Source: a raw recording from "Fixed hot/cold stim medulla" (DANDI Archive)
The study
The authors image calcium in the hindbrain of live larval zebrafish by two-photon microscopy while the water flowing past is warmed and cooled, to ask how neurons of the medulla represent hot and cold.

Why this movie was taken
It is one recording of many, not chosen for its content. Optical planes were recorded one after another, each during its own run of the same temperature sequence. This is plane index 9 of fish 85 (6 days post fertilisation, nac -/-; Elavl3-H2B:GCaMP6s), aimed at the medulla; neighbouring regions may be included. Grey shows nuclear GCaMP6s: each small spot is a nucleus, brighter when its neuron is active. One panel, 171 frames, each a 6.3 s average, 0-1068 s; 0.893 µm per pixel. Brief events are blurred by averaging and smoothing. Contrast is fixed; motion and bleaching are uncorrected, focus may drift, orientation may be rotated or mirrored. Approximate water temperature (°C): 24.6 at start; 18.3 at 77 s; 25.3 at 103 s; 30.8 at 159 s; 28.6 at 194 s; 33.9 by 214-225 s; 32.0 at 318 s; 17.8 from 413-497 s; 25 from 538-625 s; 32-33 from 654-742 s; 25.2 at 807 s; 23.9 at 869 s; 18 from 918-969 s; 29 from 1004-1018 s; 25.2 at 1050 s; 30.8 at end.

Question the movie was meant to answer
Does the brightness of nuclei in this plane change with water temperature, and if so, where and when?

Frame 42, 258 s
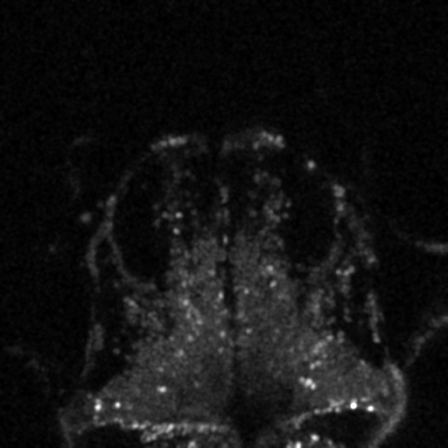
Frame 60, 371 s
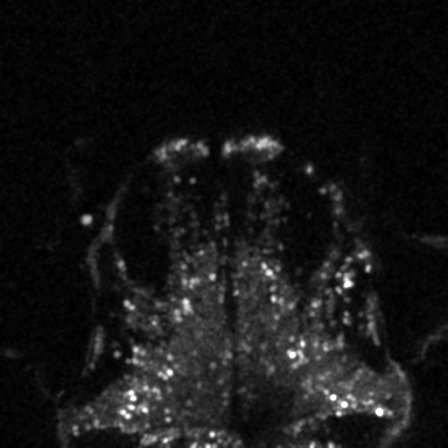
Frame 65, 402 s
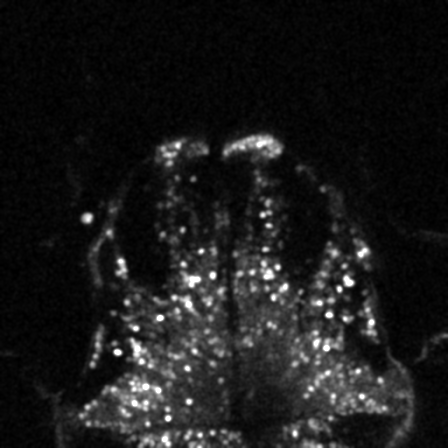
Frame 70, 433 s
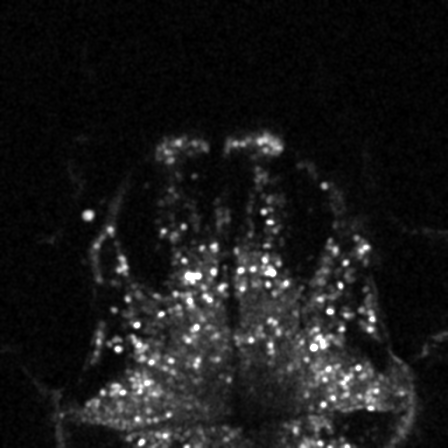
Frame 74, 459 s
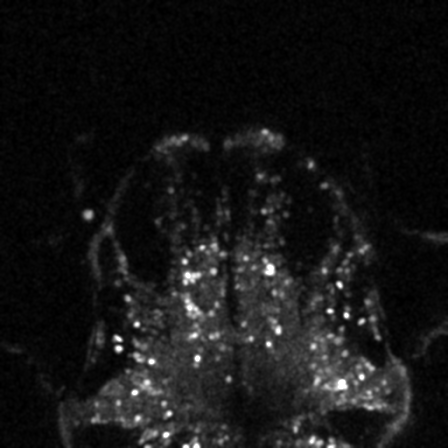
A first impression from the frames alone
Two nuclei light before a heat burst and return at later heatings: candidate heat-ramp cells distinct from the burst population. Seen: at 151 s, during fast heating, two nuclei stand out in otherwise quiet tissue, two frames before dozens of medial cells flare at 163 s. Nuclei at nearly the same places are bright at 660 s after the 653 s burst, and the deeper one is still clear at 666 s. A nucleus near the deeper position is also lit at 1005 and 1068 s, and may be the one that outlasted its neighbours at 986-1018 s. They are not prominent at 182 s or in deep cold. Inference: cells that precede and outlast a brief burst could carry heat drive, while the burst itself is a swim or arousal event. The notes treated the heat response as a burst only. The matches are by eye from contact sheets, and heating slides tissue by 3-4 µm.

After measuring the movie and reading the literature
One hindbrain cell lights at every warming
In one zebrafish larva, one hindbrain nucleus brightened during all seven warmings (once weakly) and clearly before the local burst of activity in three, but it also lit in steady cold and steady heat, and tissue shift caused by warming could explain part or all of its timing.

The first reader saw two nuclei light at 151 s, before a burst of medial hindbrain cells, and return at later heatings. Tests that would show a heating signal independent of tissue shift came out against it, and tail movement could not be tested. With in-plane slide removed, the deeper nucleus (A) keeps no linear relation to heating rate (0.02). With equal pools, only 4 of 23 heating-lit frames looked as much like frames with A dark as like other lit frames.

What is seen is still specific. A is one nucleus, at one place to within one or two pixels, with the same oval outline. It passed a low threshold in 7 of 7 warmings, which none of 155 time shifts reached, though the third was weak and the cell had been chosen by eye. It clearly led the medial burst in 3 of 7 warmings, led by a single frame in one where the order depends on threshold, coincided in two, and lit in one without a new burst. A response only to the burst is therefore refuted. Only two bursts were large, and A led one of them.

A is not a pure heat-ramp cell. Fourteen of its 37 bright frames lie outside warmings, including about 40 s in steady 17.8 C water and another period in steady 32 C water. The border nucleus (B) is real at 151-170 and 660 s, but its warmings are not reliably above chance, it was dark at 522-541 s, and in cold it is lost among bright neighbours. Two candidates do not make a class.

Tissue shift does not explain everything: A was bright with almost no slide at 289-308 s and dark with about 3 px of slide at 547-553 s, and a few closely matched frames show it dark. I put a warming-driven neuron shaped by focus at 45%, focus carrying an active nucleus into view at 35%, and coincidence at 15%. Frames are single-plane averages, so a projection is not at fault; the 6.3 s average blurs short leads, and depth was never corrected.

Heating-selective spots exceed a time-shift control in 2 of 5 other movies, one of them dim, but slide could raise those counts and A itself was identified in none. Neurons computing rate of temperature change are already described in larval zebrafish, as PMC10310322 states. What is left is one hindbrain nucleus in one fish. Whether it drives the burst, and whether the burst is a swim, is untested.

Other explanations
1. Focus shift carries an already active nucleus into the plane during warming: about 35%. For: slide correlation 0.71 for the spot (0.65 for the ring-corrected trace), heating effect lost when slide is removed, 4 of 23 equal-pool texture matches, drops coincide with texture change. Against: a few heating-lit frames do have close matches with A off (19 with 102; 28 with 39 and 108; 104 with 34; 106 with 37), and the two slide dissociations at 289-308 and 547-553 s. In-plane slide is only a proxy for depth.
2. Spontaneous or motor-linked cell that coincides with warmings: about 15%. For: steady cold and heat episodes. Against: 0 of 155 shifts reach 7 of 7 at 0.35.
3. Member of the burst population with a lower threshold: about 5%; not fully separable from the best explanation. Against: lit without a new burst in 1 of 7 and clearly earlier in 3 of 7.
4. Different nuclei at each heating: rejected for A by position and shape; open for B in the cold.

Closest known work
Nearest: PMC10310322 (passages opened; MINE, eLife 2023). Same: larval zebrafish, nuclear GCaMP6s, two-photon, temperature stimuli; it states that neurons computing rate of change of temperature were already identified (Haesemeyer 2018, cited there, not opened) and maps stimulus, behaviour and mixed cells. Different: laser heat with tail recording, no cold water flow; the passages read describe no single cell preceding a local burst. Left as new: at most one medullary nucleus lit at seven flow warmings and clearly ahead of a local burst in three, with focus shift unresolved.
PMC10624821 (passages opened; Drosophila): neurons track rate of temperature change and prime escape. Same: rate signal linked to escape. Different: fly, and respond to heating and cooling alike, whereas A is mostly dark in cooling.

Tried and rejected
Registration script failed on a library argument, rerun in a check. Full-pool texture test favoured a non-focus reading (off frames matched as well in 26 of 37), but the off pool is larger; equalising pools gave 18 of 37 overall and 4 of 23 for heating frames, so I dropped it as evidence against focus. Texture alone predicts A with r=0.36. Isomap focus axis was contaminated by cold activity. A's fast fall is not diagnostic: the burst cells at frame 27 fell to a median 0.10 in one frame. Search for A's trace elsewhere: plane 11 best 0.45 (null 95% 0.56); plane 4 0.63 (null 0.51) and fish 88 0.57 (null 0.53), at unmatched positions, and tissue slide could produce such matches. Heat cells in planes 4 and fish 88 lead the population peak inconsistently.

Processing: each frame is one plane, not a projection. Averaging 15 raw frames (6.3 s) and 1.3 px smoothing cannot create a repeated spot at one place, but can blur order, so a one-frame lead is not evidence. A nearly reaches the display ceiling (1.437 of 1.449 at 157 s), so peak sizes are compressed. Lack of motion correction is the main hazard: in-plane slide was corrected, depth was not.

